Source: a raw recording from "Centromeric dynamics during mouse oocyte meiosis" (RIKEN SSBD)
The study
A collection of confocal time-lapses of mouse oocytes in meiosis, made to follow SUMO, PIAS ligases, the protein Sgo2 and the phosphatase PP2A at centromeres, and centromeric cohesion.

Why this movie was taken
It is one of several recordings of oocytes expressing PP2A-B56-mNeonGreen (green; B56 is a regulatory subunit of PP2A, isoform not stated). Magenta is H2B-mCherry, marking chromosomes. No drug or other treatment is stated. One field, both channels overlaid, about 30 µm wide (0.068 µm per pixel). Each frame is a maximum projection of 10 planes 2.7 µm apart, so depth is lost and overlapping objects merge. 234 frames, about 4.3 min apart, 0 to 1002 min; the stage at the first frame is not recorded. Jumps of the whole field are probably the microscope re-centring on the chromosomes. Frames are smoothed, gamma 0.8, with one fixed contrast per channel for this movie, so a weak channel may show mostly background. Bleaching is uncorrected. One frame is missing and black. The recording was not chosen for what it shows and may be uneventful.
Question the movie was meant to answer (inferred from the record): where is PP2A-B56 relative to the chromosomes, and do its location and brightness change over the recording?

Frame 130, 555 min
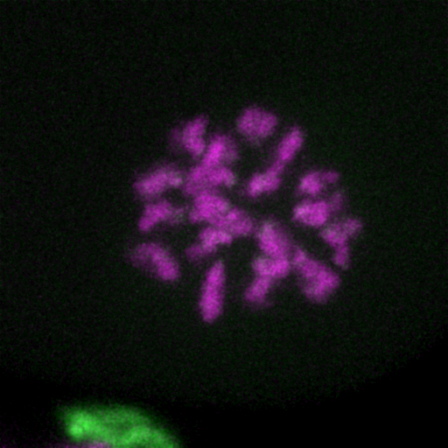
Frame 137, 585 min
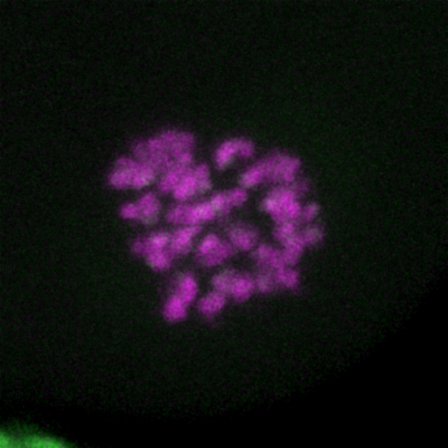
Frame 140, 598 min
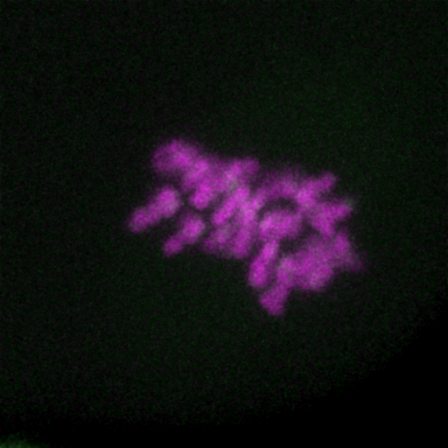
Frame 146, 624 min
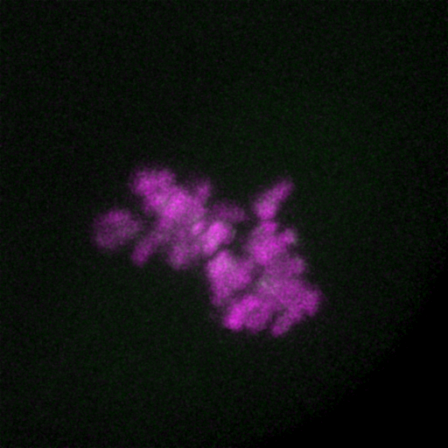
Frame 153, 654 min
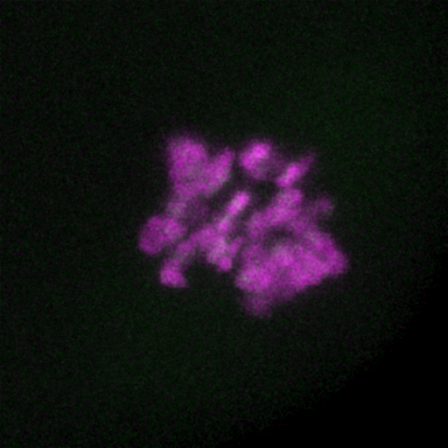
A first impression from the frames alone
PP2A-B56 on chromosomes keeps rising through about seven hours of apparent meiosis II arrest. Seen and measured in the notes: PP2A-B56 relative to H2B-mCherry falls to about 0.14 at 482-516 min and climbs to 0.31 by 1002 min, passing the metaphase I value of 0.25, while the cytoplasm stays nearly level. A cytostatic arrest might be expected to be a steady state, so slow continued loading is unexplained. Inference: a scaffold under Cdk1 control, growing numbers of phosphorylated docking sites, slow replacement of endogenous B56 by the reporter, or ageing of the arrested egg could each cause it. Bleaching would work against it.

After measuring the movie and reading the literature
Phosphatase reporter slowly refills egg chromosomes, then levels off
In four of four mouse eggs, a fluorescently tagged phosphatase subunit that had largely left the chromosomes at the end of the first meiotic division came back over several hours, along whole chromosomes and above its earlier level, and in three of the four it had nearly levelled off by the end.

When the egg leaves meiosis I it strips much of its tagged PP2A-B56 from the chromosomes, then re-enters M phase and puts it back. What is seen is the return of the tag; why it returns so slowly is untested, because there is no perturbation, no endogenous B56 stain and no control fusion.

The measurement holds. In the main movie green/red on retained chromosomes is 0.24 before anaphase I, 0.14 after and 0.31 at the end. Green rises while summed histone signal hardly changes, and the pixelwise slope more than doubles. The fall, return and overshoot above the meiosis I level occur in four of four eggs.

Artefacts were tested. Histone label leaking into green contributes at most about 0.04. In L9, polar-body chromosomes mostly stay at 0.05-0.11 while egg chromosomes in the same frames reach 0.20-0.31; in L12 this control showed no contrast. Depth is lost in the projection, so I compared pixels of equal red brightness: the rise survives in four of four, and stacking early frames on themselves does not produce it. Scatter with changing depth remains untested.

The reading needs narrowing. Loading begins in early meiosis II, slows, and is near a plateau in three of four eggs; only the main movie still climbs clearly at the end. A similar climb occurs in meiosis I. This is refilling after an anaphase reset, not drift in a steady arrest. At equal red brightness, low-ratio pixels gain 1.5-2.1 fold and centromere-like ones 1.2-1.4 fold, so broad chromatin gains more; without a centromere marker this is a proxy, and the loss of punctate contrast is partly crowding.

Supply is not settled. Cytoplasmic green is nearly constant in the main movie but doubles in L9. Corrected for cytoplasm, the rise from about 600 min survives in three of four eggs (1.24-2.24 fold) and fails in L9 (0.82), using cytoplasm values just above a clipped black level. Slow exchange of endogenous for tagged B56 would look the same.

The record holds only metadata; the probable paper, Ding et al. 2018, was not in the searchable corpus. The nearest paper opened, PMC12436617, reports gradual endogenous PP2A and Sgo2 recruitment in meiosis I and Sgo2's return in meiosis II. PMC4703885 offers a docking mechanism. PMC8967304 finds less PP2A-A at kinetochores of ageing eggs, which speaks against a general rise. What is left as new is a live, chromosome-wide time course in meiosis II, in four eggs with one tagged subunit: a new case of a known kind.

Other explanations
1. Reporter supply alone (about 20% as the sole cause; very likely contributes).
For: L9 cytoplasmic green doubles from 585-625 min to the end and ratio/cytoplasm falls to 0.82 fold. Summed H2B-mCherry also rises 1.45-1.9 fold in 3 of 4 eggs (L2, L3, L9).
Against: ratio/cytoplasm rises in 3 of 4 (L12 1.39, L2 2.24, L3 1.24 fold). These corrections are weak: cytoplasm lies just above a clipped black level, depends on depth, and in L2 it falls, which inflates that fold.

2. Slow exchange of endogenous B56 holoenzyme for reporter at constant docking sites (about 25%, overlapping the best explanation).
For: near-constant cytoplasm in L12 with rising chromatin; exponential-like approach in L2, L3, L9.
Against: does not by itself explain the fall at anaphase. Untested here.

3. Optical: crowding, z-projection, depth, wavelength-dependent scatter (about 7%).
For: L12 plate area falls about 40% and mean red rises.
Against: the rise persists at matched red in 4 of 4, and simulated stacking does not reproduce it. Depth itself could not be tested because z is lost.

4. H2B-mCherry bleaching or crosstalk (under 3%): red is stable or rising; early chromosomes are bright in red with almost no green.

5. Ageing of the arrested egg (about 3%): onset follows polar body extrusion at once and the rise slows. PMC8967304 reports lower PP2A-A at kinetochores with post-ovulatory ageing, the opposite direction.

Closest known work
Nearest: PMC12436617 (opened, passages read): endogenous Sgo2 and PP2A at mouse oocyte centromeres significantly higher in late than early prometaphase I; cites Sgo2 displaced at MI exit and recruited again at high levels into metaphase II. Same: gradual hour-scale recruitment and an MI-MII reset. Differs: fixed spreads, centromeres only, PP2A time course in MI. Left as new: a live time course in MII, the chromosome-wide pool, and the end level above MI, all with a tagged subunit.

PMC8967304 (opened): PP2A-A staining at kinetochores of MII eggs lower after 12 h of post-ovulatory ageing, SGO2 staining unchanged. Same: PP2A over hours of MII. Differs: later window, A subunit, kinetochores, opposite direction; it counts against a general rise of PP2A in arrest.

PMC4703885 (opened, passages read): Cdk1 promotes PP2A-B56 binding to chromosomal RepoMan, lost in anaphase. Same: candidate mechanism. Differs: cultured somatic cells.

PMC7072534 (opened, passages read): review of PP2A-B56 in oocyte meiosis I; no MII time course in what was read.

PMC8013787 (opened, keyword passage only): meiosis II deprotection; no B56 loading time course in the passage returned.

PMC6398977 (not opened, abstract only): B56 isoforms split between centromere and kinetochore, so the unstated isoform matters.

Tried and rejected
Rejected: H2B-mCherry crosstalk into green; mNeonGreen into red; H2B bleaching; crowding in projection as the cause of the rise (matched-red and stacking simulation).

Came out against the reading and kept: 'cytoplasm nearly level' is true in L12 only, doubles in L9, falls in L2; 'keeps rising' fails in 3 of 4; cytoplasm-corrected rise fails in L9, 0.82 fold; L12 polar body gave no contrast; punctate-share fall is mostly crowding in L2 and partly elsewhere.

Not possible: control fusion, endogenous B56, z position, source paper text. The last literature search was refused because none were left.

